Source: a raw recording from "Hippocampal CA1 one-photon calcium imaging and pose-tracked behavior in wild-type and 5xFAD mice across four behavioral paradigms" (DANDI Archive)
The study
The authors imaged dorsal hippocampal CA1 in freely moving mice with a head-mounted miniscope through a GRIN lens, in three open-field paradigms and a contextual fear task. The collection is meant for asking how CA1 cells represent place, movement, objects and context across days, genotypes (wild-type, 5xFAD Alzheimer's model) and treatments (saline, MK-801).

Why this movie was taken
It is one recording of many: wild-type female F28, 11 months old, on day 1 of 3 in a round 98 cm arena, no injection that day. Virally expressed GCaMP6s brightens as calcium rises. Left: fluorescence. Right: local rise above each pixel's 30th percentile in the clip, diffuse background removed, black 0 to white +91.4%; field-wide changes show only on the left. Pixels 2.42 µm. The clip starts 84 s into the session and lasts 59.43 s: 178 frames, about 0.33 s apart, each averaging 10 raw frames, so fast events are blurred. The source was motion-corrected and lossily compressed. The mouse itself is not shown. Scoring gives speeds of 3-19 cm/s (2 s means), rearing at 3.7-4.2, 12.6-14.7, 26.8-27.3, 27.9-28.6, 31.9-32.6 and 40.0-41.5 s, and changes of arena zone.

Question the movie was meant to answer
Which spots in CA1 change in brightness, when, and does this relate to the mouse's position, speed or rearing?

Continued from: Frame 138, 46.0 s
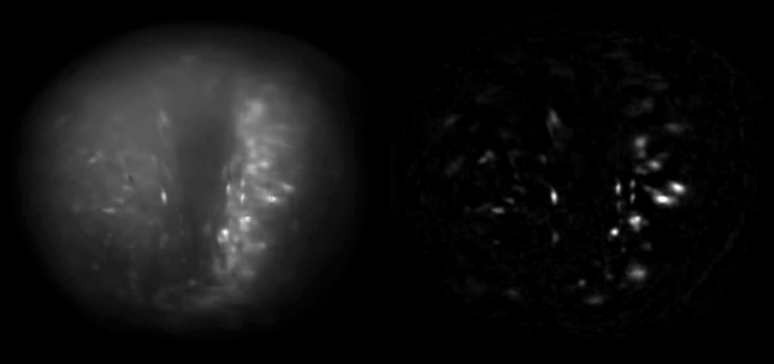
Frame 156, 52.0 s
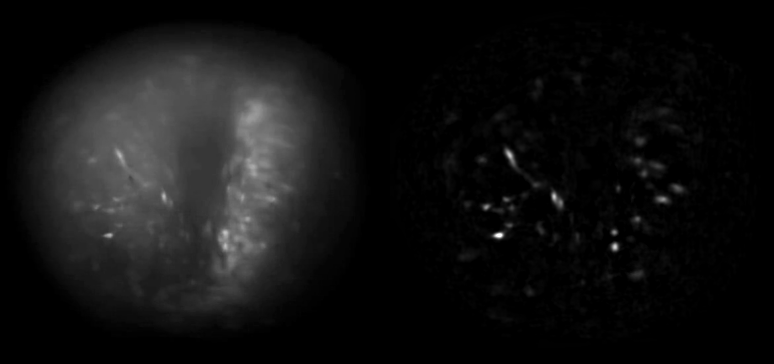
CA1 passes through a quiet spell and then shifts its activity back to the V-pair's bank. On the brightest group's bank, the two set-back cells, their neighbours and the long-lasting cell dim over six seconds. Their smooth, near-exponential falls, taking about 6-8 s to drop to a third, need little or no tapering firing if calcium clears as slowly as it appears to elsewhere in this animal. The exception is a compact cell just below the long-lasting one, faint at 50.0 s and very bright by 51.0 s, as after a burst.

Hardly any cell switches on between 46 and 48 s. Across the band, the high elongated source fades, while a compact outer cell rises between 49.0 and 50.0 s and holds. Small sources near it join by 50.0 s. The chain's second member weakens, then brightens again, and an adjoining source appears by 51.0 s. A faint line from it is clear by 50.0 s, before an elongated source at its far end becomes bright by 52.0 s. This could be a calcium-filled process or aligned cells, but the line runs beside the small dark streak, so vessel or tissue shift remains possible.

These onsets come over seven seconds after the last scored rear, so rearing is an unlikely driver. They cluster around a brief touch of the wall zone at 49.6-50.1 s, at about 4-8 cm/s, so place is possible.

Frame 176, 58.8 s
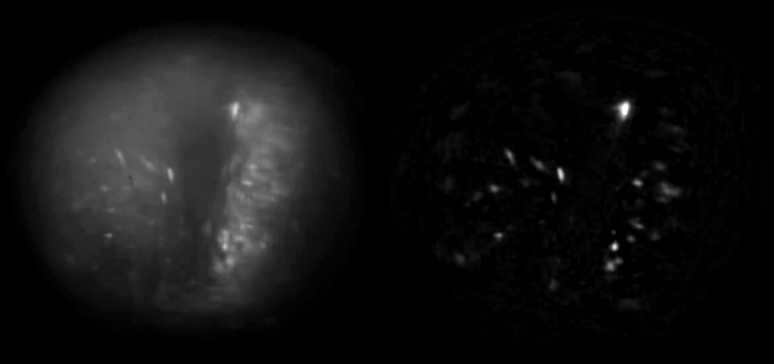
CA1 ends the clip with its most conspicuous recruitment. High on the brightest group's bank, a cell at the band's edge is undetectable at 56.4 s, saturates the display by 57.8 s and remains bright at 58.8 s, although its fluorescence has already passed a peak at about 58.1 s. A strong, brief burst in a well-focused cell is likely. The faint tail below it could be a dendrite or scattered light.

Lower on that bank, set-back cells and a pair near the tip appear by 54.4 s and largely hold, while the compact cell dims and then rebrightens by 56.4 s, suggesting renewed spiking. Across the band, the slender source at the top of the chain fires again: it is bright by 53.1 s, declines, then recovers at 58.8 s, probably through separate bursts. The chain's second member below it dims instead. The compact outer cell fades.

The faint line breaks up, and its lower part brightens at 56.4 s as the upper source dims, which favours separate, aligned sources over one process.

No rear is scored after 41.5 s, so none explains these onsets. The mouse stays in the middle zone at 3-7 cm/s, yet cells switch on at different moments, so neither the zone nor a change of speed accounts for them; tuning to exact position remains untested.

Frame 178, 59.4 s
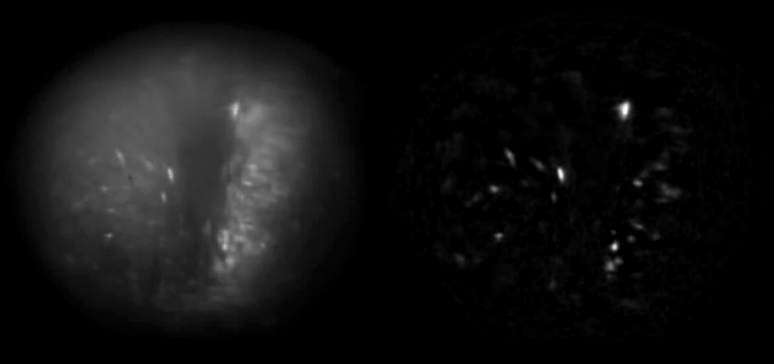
CA1 recruits no clear new cells in these last 0.6 s; calcium is mostly draining slowly from the set already active. The conspicuous cell high at the band's edge stays white on the clipped display, but in the fluorescence view it loses about a fifth of its signal, so its burst is over or nearly so. The set-back cells on its bank and the outer slender cells across the band dim slightly and together, while the slender source beside the band is still rising until about 59.1 s. Its opposite course argues against a general fall in focus and fits separate calcium clearance and entry in individual cells.

Over the minute, CA1 passed activity among sparse, changing subsets on both banks, and some cells fired repeatedly. Several onsets overlapped rears, but many came before them or long after, so rearing alone does not explain the turnover. The number of cells switching on also shows no relation to the 2 s speeds. Place remains a plausible driver, but arena zones are too coarse, and too few were revisited, to show it; that needs the tracked path aligned to each cell over repeated visits.

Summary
CA1 cells report firing here through calcium: spikes admit it, GCaMP6s brightens within a frame or two, then dims. In this mouse the dimming is slow, with a time constant of typically 3-4 s and up to 10 s after the strongest events, so brightness marks recent as well as present firing. Throughout the minute, sparse and changing subsets took turns while many neighbours stayed quiet. At 0 s a tight group beside the dark central band dominated; by 9.1 s it was fading, and a cell low on the opposite bank, itself past its 5 s peak, was brightest. New cells joined around the 12.6-14.7 s rear, including an adjoining pair at 13.8-15.4 s. Cells along the V-pair's side of the band brightened in sequence at 21.5-23.5 s. From 29 s, firing concentrated in a compact neighbourhood across the band, where one cell peaked at about 31-35 s and then decayed for over twenty seconds. About ten cells rose together as the last rear ended (41-42.3 s), and a conspicuous cell appeared high at the band's edge between 56.4 and 57.8 s. Onsets were otherwise mostly staggered, which fits partly shared, cell-specific drive.

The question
The movie answers this partly. It shows clearly which spots change and when: compare the tight group (0.0 s), the low cell (9.1 s), the chain (23.5 s), the long-lasting cell (40.0 s) and the late band-edge cell (59.4 s). Rearing does not explain most of the turnover. Cells switched on slightly more often during rears than outside (3.1 against 2.3 per second), a difference that chance timing could give. The chain formed between rears, and strong recruits appeared long after the last one ended at 41.5 s. Speed in 2 s bins did not predict how many cells switched on. Onsets were commonest by the wall (3.2 per second) and rarest in the centre (1.6), but there were only two long wall visits, and crossings of zone borders carried no clear excess of onsets. Place tuning of single cells is not testable from zones alone.

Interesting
1. The chain's slender source brightened around 12.4-14.1, 17.8, 21.5-23.5, 53 and 59 s, and sits where one limb of the V-shaped pair glowed at 0 s; the third member was also bright at 0 s and the second fired again at 45 s. The members recur in different combinations, so these could be partly overlapping ensembles. Sideways tissue movement was about 1 µm at most, so a lateral shift is unlikely, but depth or vessel-width changes are not excluded. Cell extraction with a calcium-insensitive reference would test this.

2. The long-lasting cell looked constant for some 10 s only because the display was clipped. Its unclipped rim held for about 4 s, while the mouse was by the wall, then fell with a time constant of about 8 s, so neither 15 s of firing nor an unusually broad place field is needed. Measured the same way, typical decay was 3.5 s here, 3.0 s in this mouse on day 3, and 1.8 s in another wild-type mouse (F36). Slow calcium clearance in this preparation, perhaps from extra calcium buffering by the sensor, is a guess; comparing decay with expression level across mice would test it.

3. Blurred sources at the band's top strengthened around five of the six scored rears and weakly at the 12.6 s one, usually starting a fraction of a second to over a second before. The signal there was about twice as high during rears as outside, and no time-shifted copy of the rears matched it, whereas other regions showed no such link. The region was chosen after seeing it, and rears often fell at the wall. It could be preparatory neuropil or cell activity, blood volume, or focus changing as the head lifts; accelerometry and a calcium-insensitive reference across many rears could separate these.

4. A diffuse brightening travelled down the V-pair's bank at 34.2-36.9 s, at roughly 0.2 mm/s. It is one case, faster than reported calcium microwaves (PMC11265795), and its source is unknown.

